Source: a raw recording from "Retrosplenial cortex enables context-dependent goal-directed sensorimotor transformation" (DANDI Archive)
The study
Thirsty head-fixed mice can earn water by licking within 1 s of a brief single-whisker deflection, but only during one of two background noises, which alternate every 20 trials; licking after a tone is always rewarded. The authors ask how context changes cortical activity flow from sensation to movement.

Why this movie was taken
One of many sessions imaging left dorsal cortex through the skull; the excerpt was not chosen for its content. Awake mouse PB185; jRGECO1a (line inferred), brighter means more population calcium, but blood volume also alters brightness; single cells are not resolved. One grey dF/F panel, -2.8% (black) to +9.6% (white), each pixel's 25th percentile subtracted; no haemodynamic, motion or bleaching correction. Anterior right, lateral up, midline at bottom; top right corner is outside the brain and can flicker. Pixels 27.8 µm; 0.15 s per frame (15 raw frames averaged), 0-29.85 s. Pink noise (whisker unrewarded): whisker 2.9 s (first lick ~3.6) and 9.7 s (~10.1), no water; tone 18.9 s (~19.8), water; no-stimulus trial 26.5 s, no lick response. Other movements unlisted. Approximate positions (x,y %): whisker S1 36,42; whisker S2 34,26; auditory 26,18; tongue/jaw S1 61,41; tongue/jaw M1 74,52; anterolateral motor 80,66; whisker M1/M2 70,81; retrosplenial 43,90.

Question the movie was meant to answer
Does cortical brightness change around whisker, tone, licking and no-stimulus times, and if so where and when?

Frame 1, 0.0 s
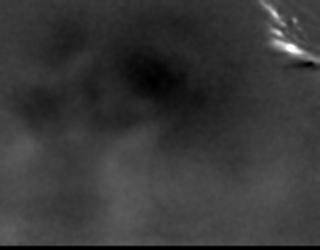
The left dorsal cortex of an awake, thirsty mouse lies under this field, with whisker, auditory and tongue/jaw sensory areas laterally, motor areas anteriorly and retrosplenial cortex near the midline. When neurons fire, calcium enters them and binds jRGECO1a, so each pixel sums the calcium of many cell bodies and processes. From other work, a whisker deflection reaches S1 and S2 through brainstem and thalamus within tens of milliseconds, then spreads to whisker motor cortex, while anterolateral motor and tongue/jaw areas help plan and drive licking. With 0.15 s frames, the first steps of that relay will probably merge. The excerpt tests whether a whisker touch unrewarded in this noise, a rewarded tone, licking and a no-stimulus trial are accompanied by different cortical activity.

Now, 2.9 s before the first whisker stimulus, the cortex is fairly quiet but not uniform. Most areas sit near their baseline, medial cortex towards retrosplenial is slightly brighter, and lateral somatosensory cortex between the whisker areas and tongue/jaw S1 is the dimmest patch. That dip could be a lull in local firing or more blood absorbing light; a single frame cannot separate them. No sensory or motor area stands out as active.

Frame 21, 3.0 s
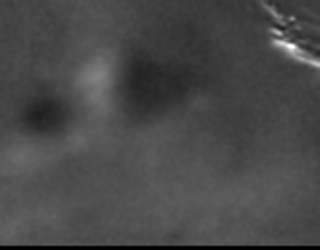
Before any whisker stimulus, lateral cortex is already active in brief, regional episodes. The dim lateral somatosensory patch gives way by 1.1 s to a broad rise centred near tongue/jaw S1, which narrows by 1.5 s. By 2.0 s tongue/jaw cortex has dimmed, while cortex between it and the whisker areas, and posterior cortex, are brighter; at 2.3 s that middle patch and tongue/jaw S1 drop into a deep low, and tongue/jaw S1 flares again at 2.7 s. Swings within half a second are probably mostly population firing, since blood volume usually changes more slowly, so the opening lull was likely one phase of ongoing activity. Unlisted whisking or orofacial movements could drive it.

Now, about 0.1 s after the whisker deflection, a compact patch near whisker S2, slightly posterior to its mapped position, has brightened, with a weaker rise at whisker S1. Earlier episodes elsewhere were larger, but no earlier activity at this site stood out even half as much from its surroundings. In a related whisker-licking task, a deflection evokes focal activation in whisker S1 and S2 (PMC8285666), so this is probably a touch response, though one trial cannot rule out coincidence. Anterolateral motor cortex shows no distinct rise, and the first lick is still about 0.6 s away.

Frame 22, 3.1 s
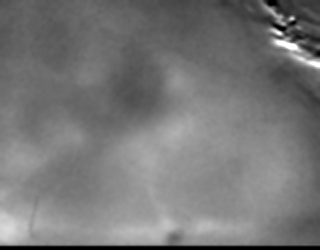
Within one 0.15 s step, about 0.25 s after the whisker deflection, much of dorsal cortex becomes more active together. Medial and frontal cortex, including whisker M1/M2 and the anterolateral motor area, brighten broadly, as do the cortex just medial to tongue/jaw S1 and the retrosplenial side near the midline. The patch near whisker S2 no longer stands out, and lateral somatosensory cortex just anterior to whisker S1 rises too but stays dimmest.

Blood volume is probably too slow for this jump, so widespread calcium entry is its likeliest main source. The spread fits touch signals reaching motor areas, but its breadth also suggests arousal or movement starting before the lick, still about 0.45 s away. Sharper vessel outlines and stronger flicker at the skull edge hint that the brain shifted, which supports movement and may add some brightness. Anterolateral motor cortex does not lead its neighbours, so lick planning cannot be singled out.

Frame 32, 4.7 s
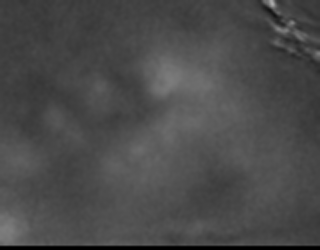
Tongue/jaw S1, then limb or trunk cortex, come to the front of the widespread rise around the first lick, before activity wanes. A compact peak close to tongue/jaw S1 is strongest at 3.3 s, about 0.3 s before the first recorded lick (~3.6 s), while a broad frontal arc including tongue/jaw M1 and anterolateral motor cortex is also raised. The peak is already fading by 3.6 s. Because it precedes spout contact, jaw opening, tongue movement or a copy of the motor command is a likelier source than touch from the spout; anterolateral motor cortex still shows no clear lead.

By 3.6–3.9 s the strongest activity lies posteromedially, probably in limb or trunk cortex, with its maximum at about 3.8 s, suggesting that posture or limbs joined the movement. Tongue/jaw S1 rises again at 4.2–4.3 s, perhaps with further licking. Whisker S1 stays dim, and cortex beside whisker M1/M2 falls below its neighbours, so the signal no longer resembles a touch response.

By 4.7 s most areas have dimmed, with no water delivered. Calcium clearance and ending movement probably contribute, but delayed blood inflow could deepen the fall.

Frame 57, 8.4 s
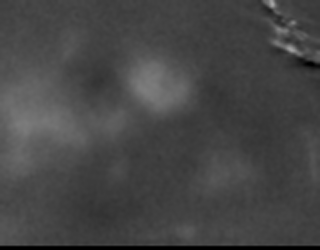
With no listed stimulus in this interval, the cortex moves through spontaneous regional states. By 5.8 s the raised orofacial activity has gone, and at 6.0 s tongue/jaw S1 falls into a deep low that spreads to frontal motor areas by 6.5 s. Meanwhile a compact posterior patch, probably in visual or association cortex, is active from 5.9 to 6.8 s. By 7.1 s posterior cortex has dimmed too, then at 7.8 s activity is broadly higher, including near tongue/jaw S1 and retrosplenial cortex.

Now activity is regional again, strongest between whisker S1 and tongue/jaw S1 and in a band behind whisker S1, with a weak rise lateral to whisker M1/M2; cortex near whisker S2 is dim. Posterior cortex reverses within about 0.6 s, which favours changing population firing, perhaps linked to arousal or unlisted movement. Delayed blood inflow after licking could deepen the slower frontal dimming, and a vessel outlined faintly from about 5.4 to 6.5 s, some 2 s after the lick, suggests blood contributes. These swings match the earlier S2-adjacent rise in size, but none places a comparable focus at that site, so they only partly weaken its assignment to touch.

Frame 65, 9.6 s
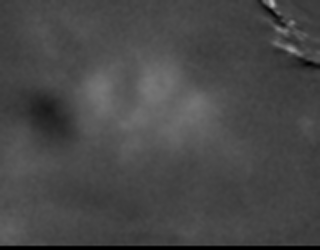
Just before the second whisker deflection, cortex goes through another set of spontaneous regional states, so touch will arrive on an already changing background. The patch between whisker S1 and tongue/jaw S1 fades by 8.6 s, when a focus just anterior to whisker S1 and posterior cortex are active. By 9.0 s that patch is below its surroundings, and at 9.4 s nearby cortex flares. Now the rise has split into foci between whisker S1 and S2, in the flaring patch and near tongue/jaw S1. The whisker-area focus was faintly present at 9.4 s, so it began before the touch.

Posterior cortex, probably visual, and a smaller area towards retrosplenial cortex drop abruptly at 9.2 s. The medial dip is gone by 9.3 s, while the lateral one shrinks and is still recovering. Brief, shared silence of local neurons is the likeliest cause. In one transgenic line jRGECO1a fluorescence halves within 0.11–0.18 s after firing (PMC6181368), so the indicator can probably follow so fast a fall. The skull edge is steady, and a calcium-insensitive tdTomato recording from another mouse lacks such compact lows, which argues against motion, optics or blood as the main source.

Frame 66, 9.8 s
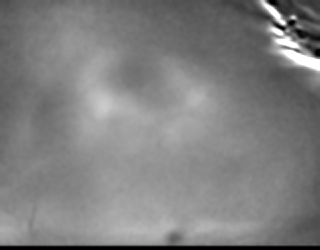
Around the second whisker deflection, dorsal cortex brightens almost everywhere within one 0.15 s step, about 0.3 s before the first lick. On top of this, the strongest focus now sits at the posterior edge of whisker S1, just medial to the focus between S1 and S2 that preceded the touch. Its place and timing fit thalamic touch input reaching S1, but continued growth of the earlier activity cannot be excluded. Tongue/jaw S1 keeps a second focus, while the patch between them rises little and now lies below its surroundings.

Medial and frontal cortex rise broadly, with no distinct peak in whisker M1/M2 or anterolateral motor cortex, so the frame resolves neither a sensory-to-motor relay nor lick planning. As at 3.1 s, arousal or movement probably contributes. The sharp midline vessel outlines and strong skull-edge flicker suggest brain motion, so part of this uniform gain may not be calcium. The posterior dip has largely filled.

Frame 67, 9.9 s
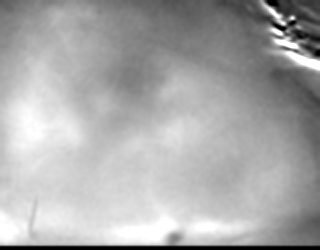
Dorsal cortex shifts from a whisker-area focus to a much stronger widespread activation, about 0.2 s after the deflection and 0.2 s before the first lick. Posterior cortex, probably visual or association, goes from among the dimmest areas to a broad peak, while retrosplenial and medial frontal cortex along the midline rise to near the display ceiling. The S1-edge focus gains nothing and sinks into its surroundings. Such brevity fits a short touch volley, but spontaneous foci here were equally brief.

A second, weaker focus appears medial to tongue/jaw S1, perhaps in limb cortex. Anterolateral and whisker motor cortex rise with their neighbours rather than leading them, and the patch between whisker and tongue/jaw S1 stays low.

As at 3.1 s, arousal or movement onset is a likely driver, now with a posterior emphasis; in other mouse work, both raise visual cortical activity. The posterior peak overlaps the 9.2 s dip, so rebound firing is possible. Blood volume is probably too slow, but motion may add to the midline signal.

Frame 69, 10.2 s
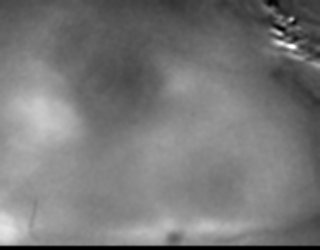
The widespread activation is already subsiding as the first lick begins (~10.1 s), so it is tied more closely to the run-up to movement than to tongue contact. By 10.2 s almost all of dorsal cortex has dimmed, unevenly, to a little over half of its 9.9 s level; what remains is still about as strong as the peak before the first trial's lick. Posterior cortex keeps the strongest regional activity, shrunken and peaking slightly further forward, and the midline stays raised. Whisker S1 and the patch toward tongue/jaw S1 merge into one broad trough, so no sustained touch response remains.

A small focus beside tongue/jaw S1 stands out because it fades less than its neighbours, perhaps reflecting jaw or tongue input; as in the first trial, orofacial activity does not grow once licking begins. Tongue/jaw M1 and anterolateral motor cortex show no separate peak, while cortex just lateral to whisker M1/M2 is relatively low.

Reduced firing with calcium clearance probably drives much of the fall. Skull movement before and during it may exaggerate the shared change, and incoming blood may begin to contribute.

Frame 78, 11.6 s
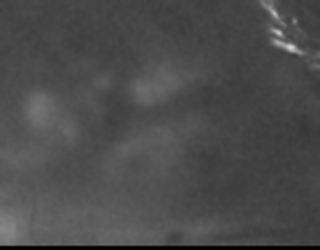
After the unrewarded lick, the cortex quietens broadly, interrupted by one brief second rise led by limb or trunk cortex. Most of the shared dimming is over by 10.7 s, with frontal and motor areas low and without a separate peak. Falling firing and calcium clearance probably lead, while delayed blood inflow could deepen the later loss.

At 10.9 s cortex medial to the whisker and tongue/jaw areas, probably limb or trunk somatosensory cortex, flares within one 0.15 s step, as an arc about twice as bright as just before. Midline, medial frontal and retrosplenial cortex rise with it, while tongue/jaw M1 and anterolateral motor cortex gain little. The arc has largely faded by 11.3 s. The skull edge shifts at the same moment, so a posture or limb movement is the likeliest driver, and brain motion may add some shared gain. Limb or trunk cortex was also suspected at 3.6–3.9 s, though its delay after the lick is longer here.

As the arc fades, a focus appears beside tongue/jaw S1 at 11.3 s, then lies further back toward whisker S1 by 11.6 s; jaw or facial movement may drive it, but spontaneous episodes were similar. Posterior activity, probably visual, shrinks to a weak, stable focus. Whisker S1 shows no separate late touch response.

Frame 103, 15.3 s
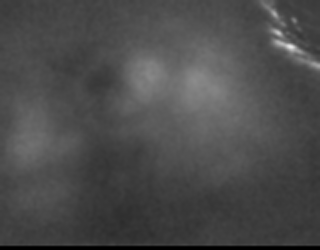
With no listed stimulus, the cortex moves from small local flares into the deepest and broadest lows so far. At 12.2 s a trough occupies posterior cortex, probably visual or association, while a patch near auditory cortex stays active. By 12.8 s the main trough covers tongue/jaw and anterolateral motor cortex. At 13.2 s it reaches the display floor across whisker S1 and S2, tongue/jaw S1 and the cortex between them. At 13.8 s the low moves back: posterior cortex and whisker S1 fall to the floor, about a fifth of the visible cortex, while tongue/jaw cortex is already back at baseline. By 14.1 s frontal cortex has recovered, but whisker S1 and posterior cortex remain low.

The likeliest cause is brief, shared silence of local neurons, letting calcium fall below its usual resting level. In other work, locally regulated silent periods lasting hundreds of milliseconds mark low arousal, including in awake animals (PMC4686423), though arousal was not measured here. Blood volume probably reverses too slowly to explain these swings, and the skull edge is steady through the deepest ones.

A brief medial rise at 14.4 s comes with a small skull-edge shift. By 14.7 s only weaker lows remain. Now foci beside tongue/jaw S1 and between it and whisker S1 are active, perhaps rebound firing or unlisted orofacial movement.

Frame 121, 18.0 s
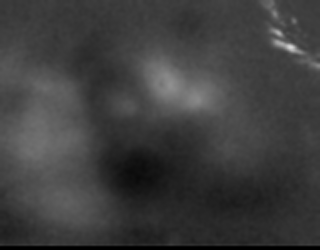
Still with no listed stimulus, and 0.9 s before the tone, the cortex keeps swinging between local lows and rebounding foci. The patch between whisker and tongue/jaw S1 falls from active to low by 15.8 s, flares by 16.2 s, is low again at 17.1 s and partly recovers by 17.6 s. Lows also visit other areas: posterior retrosplenial cortex and medial frontal cortex at 16.2 s, then a band through tongue/jaw S1 and M1 from 17.6 to 17.9 s.

Now tongue/jaw S1 and cortex just behind it form twin foci, while a deep low occupies cortex medial to whisker S1, probably limb or trunk. Posterior cortex, probably visual, is broadly active. Tongue/jaw S1 goes from deep low to peak within one 0.15 s step, which favours rebound firing after shared silence over blood flow, though unlisted jaw movement remains possible. The nearly steady skull edge argues against large brain motion. Any tone response must be judged against this unstable baseline.

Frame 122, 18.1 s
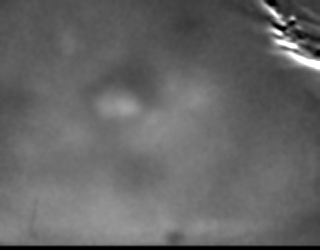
Cortex brightens almost everywhere within one 0.15 s step, although the tone is still about 0.8 s away. The rise is largest in medial cortex: the deep low medial to whisker S1 nearly fills, and retrosplenial and midline cortex become broadly bright. Posterior cortex, probably visual, gains little and no longer stands out. Unlisted movement or arousal is the likeliest driver, as suggested at 3.1 and 9.8 s. Strong skull-edge flicker and midline vessel outlines return, supporting movement, but brain motion may account for part of the shared gain.

Whisker S1 turns a faint patch into the strongest focus without a listed deflection, perhaps through self-generated whisking or spontaneous firing. Tongue/jaw S1 barely gains and no longer stands out, and the focus just behind it dims against the rise, so local activity reorganises beneath it. A global rise and an S1 focus can therefore occur without a listed touch. This focus lies further forward than the one at 9.8 s, which sat at the posterior edge of whisker S1, so it weakens that touch reading only partly.

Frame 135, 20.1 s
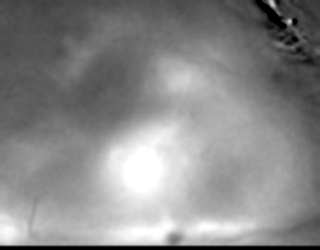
After the tone (18.9 s), auditory cortex lights up briefly, together with the start of a sustained medial and frontal activation that outlasts it and leads into licking. The 18.1 s rise has gone by 18.8 s, when nearly all areas are low. At 19.1 s a compact focus close to the mapped auditory area stands out more clearly from its surroundings than any earlier activity there, then is mostly gone by 19.4 s. Its place, delay and brevity fit a tone response, though a smaller focus arose there without a tone at 4.2 s.

In the same step medial, frontal and limb or trunk cortex rise. By 19.2 s, 0.6 s before the first lick, the strongest rise away from the midline is in cortex medial to tongue/jaw S1, probably limb cortex, with a weaker frontal arc including anterolateral and tongue/jaw motor cortex. The pattern persists through 19.8 s, unlike the brief 9.9 s burst, fitting lick preparation, though arousal or postural movement could contribute. Tongue/jaw S1 climbs gradually and peaks at about 20.0 s, as licking starts.

By 20.1 s cortex posteromedial to tongue/jaw S1, probably limb or trunk, exceeds the display ceiling. Posteromedial cortex also rose after the unrewarded lick at 3.6–3.9 s, so posture or limb movement is likely; water may invigorate it. Blood flow and brain motion poorly explain so fast and focal a burst. Whisker S1 stays relatively low.

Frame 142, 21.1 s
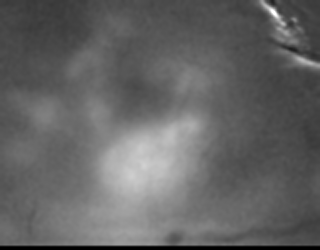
Limb or trunk cortex, posteromedial to tongue/jaw S1, sustains and enlarges its burst before activity recedes across dorsal cortex. The area above the display ceiling is largest at 20.3 s and reaches furthest forward at 20.4 s, then contracts to a core that stays above the ceiling until about 20.9 s. So long a burst fits continued postural or limb movement during reward licking better than a brief tone response. A projection just medial to tongue/jaw S1 persists to 21.1 s, perhaps from forelimb or orofacial cortex.

Frontal motor cortex fades from 20.6 s, including the anterolateral and tongue/jaw areas, and tongue/jaw S1 weakens after it. By 21.0 s the remaining frontal and midline activity and the burst drop sharply together. Reduced firing and calcium clearance probably contribute, but the skull edge changes abruptly at 20.9 s, just before, so brain shift may exaggerate this step; arriving blood could add to it.

Against this decline, a weak posterior focus, probably visual, and a band at the posterior edge of whisker S1 emerge, while cortex between whisker and tongue/jaw S1 is now the deepest relative low.

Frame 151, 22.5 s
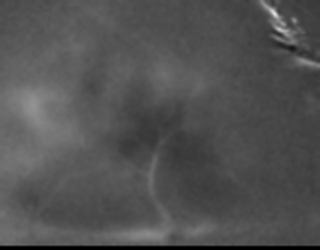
Limb or trunk cortex ends its long post-lick burst, and blood flow now visibly shapes the signal. At 21.3 s the burst is still strong, then it loses about half its strength within 0.3 s, most completely in its anterior projection. Firing probably dropped quickly, perhaps as the movement ended. A posterior remnant fades more slowly, and by 22.5 s the front of this territory is back near baseline and darker than its surroundings.

A branching vessel running to the midline stands out from 21.6 s and is clearest now, about 2.7 s after the first lick, with a bright strip along the midline. The same vessel appeared more faintly about 2 s after each unrewarded lick (around 6 and 12.3 s), which supports a delayed blood response to the preceding activity. It is probably a vein reaching the sagittal sinus: extra blood flow would carry more oxygenated blood, which absorbs less red light, while swollen tissue vessels would darken the surroundings. The dark patch therefore needs no unusual silence; fading firing plus blood can account for it, although fading tissue signal also exposes the vessel.

Posterior cortex, probably visual, strengthens until about 22.4 s, then starts to weaken in part. A focus near auditory cortex and whisker S2 flares around 21.9 s and fades, while frontal motor areas stay quiet.

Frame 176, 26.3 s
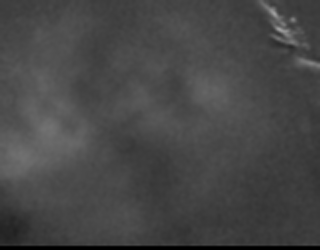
With licking-related activity over, the cortex returns to alternating silence and rebound, which sets the background for the no-stimulus trial 0.2 s from now. Posterior cortex, probably visual, falls from a bright focus to near the display floor within one 0.15 s step at 22.9 s, while a smaller low visits retrosplenial cortex. Posterior cortex is active again by 24.3 s, collapses into a compact, round low at 25.6 s, and now holds foci once more. Such fast, repeated reversals in one territory, beside a steady skull edge, fit local neurons falling silent together. A posteromedial low present by 24.9 s persists longer, so blood could contribute there.

The vein fades by 23.7 s and the midline strip soon after, consistent with the post-burst blood response subsiding. At 24.8 s medial cortex brightens for about 0.3 s as the skull edge shifts, including probable limb or trunk cortex and, more briefly, retrosplenial cortex. A small movement probably drives this, with some brain motion in the shared part; limb or trunk cortex stays weakly active to 25.1 s, so its earlier low was temporary.

Tongue/jaw S1 flares at 24.3 s and again around 25.5–26.0 s, perhaps with unlisted jaw movement. Frontal motor areas stay quiet, without visible lick preparation.

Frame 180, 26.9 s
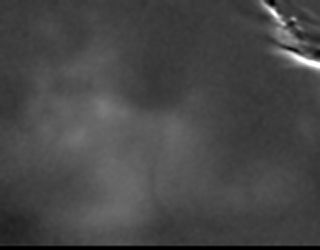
Across the no-stimulus trial start (26.5 s), the cortex passes from local foci into a modest medial rise, with no sign of lick preparation. Posterior cortex, probably visual, and tongue/jaw S1 were already strengthening by 26.4 s, and a band links tongue/jaw S1 toward whisker S1 at 26.6 s. The tongue/jaw focus has faded by 26.7 s, so this looks like continuing spontaneous activity. The posteromedial low spreads and shrinks within about 0.3 s, so local silence probably outweighs blood there.

By 26.9 s cortex medial to the whisker and tongue/jaw areas, probably limb or trunk, and toward retrosplenial cortex brightens, while cortex between whisker and tongue/jaw S1 falls low. Medial frontal cortex rises only weakly, and anterolateral and tongue/jaw motor cortex stay low. The skull edge flickers strongly, suggesting a non-licking movement, though brain shift may add to the rise. A focus appears at whisker S1's posterior edge without a deflection, where the 9.8 s focus lay, but stands out only about half as much. Spontaneous or movement-related activity can thus reach this site, so the touch reading remains probable rather than certain.

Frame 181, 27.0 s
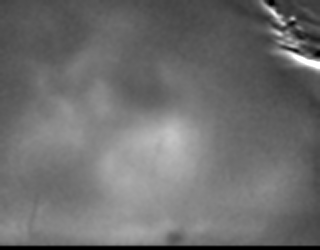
Limb or trunk cortex leads a strong, widespread activation about 0.5 s into the no-stimulus trial, with no whisker touch or tone to drive it and no lick response. The medial rise of 26.9 s grows within one 0.15 s step into a focus posteromedial to tongue/jaw S1, with a weaker extension back toward retrosplenial cortex. This territory overlaps the post-lick burst of 20.1 s, though it stays below the display ceiling, so its activation does not require reward licking. A postural or limb movement, perhaps with arousal, is the likeliest driver.

Medial frontal cortex and the midline also rise, whereas anterolateral and tongue/jaw motor cortex gain less and form no peak, so lick preparation is not evident. The focus at the posterior edge of whisker S1 no longer dominates, and the patch toward tongue/jaw S1 remains relatively low. Blood volume is probably too slow for this jump, but sharper midline vessel outlines and changing skull-edge flicker suggest brain motion adds to the shared gain.

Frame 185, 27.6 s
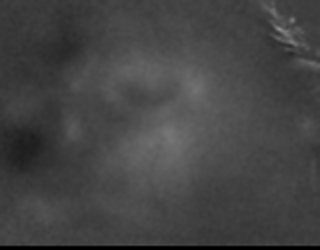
Limb or trunk cortex outlasts the widespread activation, then quietens gradually without any lick-related sequel. The midline and medial frontal rise has nearly halved by 27.2 s and is gone by 27.3 s, while the focus posteromedial to tongue/jaw S1 holds its strength at 27.2 s and sharpens into a core with an arm running posteriorly. Skull-edge flicker subsides by 27.3 s, so brain motion probably inflated the shared gain; the core remains strong then, is about half its peak by 27.4 s and is still weakly active now, supporting local firing. A brief postural or limb movement could explain this; the burst is weaker and much shorter than the reward-lick one.

Posterior cortex, probably visual, holds a focus at 27.3 s that shrinks as a deep, compact low forms behind it by 27.6 s; a weaker low lies near auditory cortex. These lows probably mark returning local silence. Weak activity now rims the trough between whisker and tongue/jaw S1, with a small focus at tongue/jaw S1, but frontal motor cortex shows no lick preparation.

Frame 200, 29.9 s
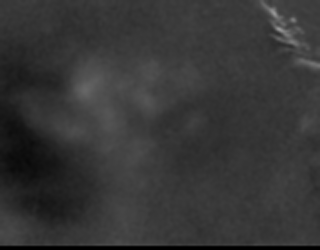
Lateral somatosensory cortex rebounds from its trough, then activity breaks into shifting foci before posterior cortex falls deeply low. By 27.9 s a broad patch over whisker S1 and toward S2 flares alongside tongue/jaw S1. It shrinks to a focus near whisker S1 by 28.4 s, and a streak toward tongue/jaw S1 appears at 28.7–28.8 s. Retrosplenial and posterior cortex strengthen too; the retrosplenial focus peaks near 29.3 s, then fades. At 29.6 s a band from whisker S1 toward the midline brightens as the skull edge shifts, probably with a small movement.

By 29.9 s a very dark low spans posterior cortex, probably visual, and extends medially. Its compact spread resembles the earlier lows beside a steady skull edge, so shared silence is likeliest, though the edge is still settling here and blood may deepen it. A focus remains behind the whisker areas without a deflection; it lies behind and stands out less than the one near S2 at 3.0 s.

Frontal motor cortex stays quiet, with no lick preparation. Across the excerpt, the clearest event-linked signals surround licking, with the strongest burst in probable limb or trunk cortex. Whisker touch and tone were followed by smaller foci in the expected sensory areas, but with so few trials and frequent spontaneous foci these remain probable responses.

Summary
Neurons in the mouse's dorsal cortex take in calcium when they fire, so jRGECO1a brightness follows local population activity, mixed with slower blood signals and occasional brain motion. Without listed stimuli, regions alternated between focal activity and deep lows, probably shared silence and rebound (0.0, 9.2, 13.2–14.1, 25.6, 29.9 s).

After the first whisker deflection, a focus near whisker S2 (3.0 s) was followed by widespread activation at 3.1 s and a tongue/jaw S1 peak at 3.3 s, before the first lick. The second deflection was followed by a focus at the edge of whisker S1 and widespread activation at 9.8–9.9 s, which was already subsiding as licking began; a second rise, led by probable limb or trunk cortex, came at 10.9 s. After the tone, a brief auditory focus appeared at 19.1 s with the start of a medial, limb and frontal rise that lasted until licking. A burst in probable limb or trunk cortex then exceeded the display ceiling from 20.1 to about 20.9 s and faded after 21.3 s. A probable vein stood out afterwards (clearest at 22.5 s), suggesting a blood response. A similar but weaker, shorter burst came at 27.0 s in the no-stimulus trial, without licking. Arousal and unlisted movement probably drove much of the widespread activity.

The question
Partly. Brightness changes most clearly around licking: broad rises precede it (3.1, 9.8–9.9, 19.1–19.8 s). Tongue/jaw S1 peaks before the first lick (3.3 s) or just after it starts (20.0 s), and posteromedial, probable limb or trunk cortex is strongest after it (3.6–3.9, 20.1–21.3 s). Whisker-area foci at 3.0 and 9.8 s fit touch, and each stands out more than any other activity at its site in the excerpt, but weaker or displaced foci also occur without deflection (18.1, 26.9, 29.9 s). A compact auditory focus at 19.1 s fits the tone. With so few trials these are probable responses, not proven ones. The no-stimulus trial also shows a strong medial activation (27.0 s), but no frontal lick preparation. Motion and blood contribute to some changes. With one tone, two deflections and only the unrewarded noise, the movie cannot reveal context effects or establish a sensory-to-motor sequence.

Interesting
1. Compact, deep lows recur within fractions of a second in posterior and lateral cortex (9.2, 13.2–14.1, 25.6, 29.9 s). They could be local down states during low arousal in an awake mouse; local silent periods in awake animals have been linked to low arousal (PMC4686423). I am fairly confident that they are neural, because a tdTomato recording from another mouse lacks them, but less so about arousal; pupil tracking and local electrophysiology would test this.

2. Probable limb or trunk cortex bursts after reward licking (20.1–21.3 s) and, more weakly, without licking (27.0–27.4 s). In another session from this mouse it burst around reward licking and also after a deflection with no lick response. It may report posture or limb movement that accompanies licking, rather than reward itself. I am moderately confident in a movement link but less so in the area's identity; paw and body video plus somatotopic mapping would help.

3. A branching vessel stands out from 21.6 s and fades by 23.7 s, after the long burst, and appears more faintly about 2 s after each unrewarded lick (around 6 and 12.3 s). It is probably a vein carrying more oxygenated blood, which would mean haemodynamics shape post-lick lows. I am fairly confident that blood contributes, less so that oxygenation explains it; multiwavelength reflectance imaging could separate oxygenation, volume and calcium.

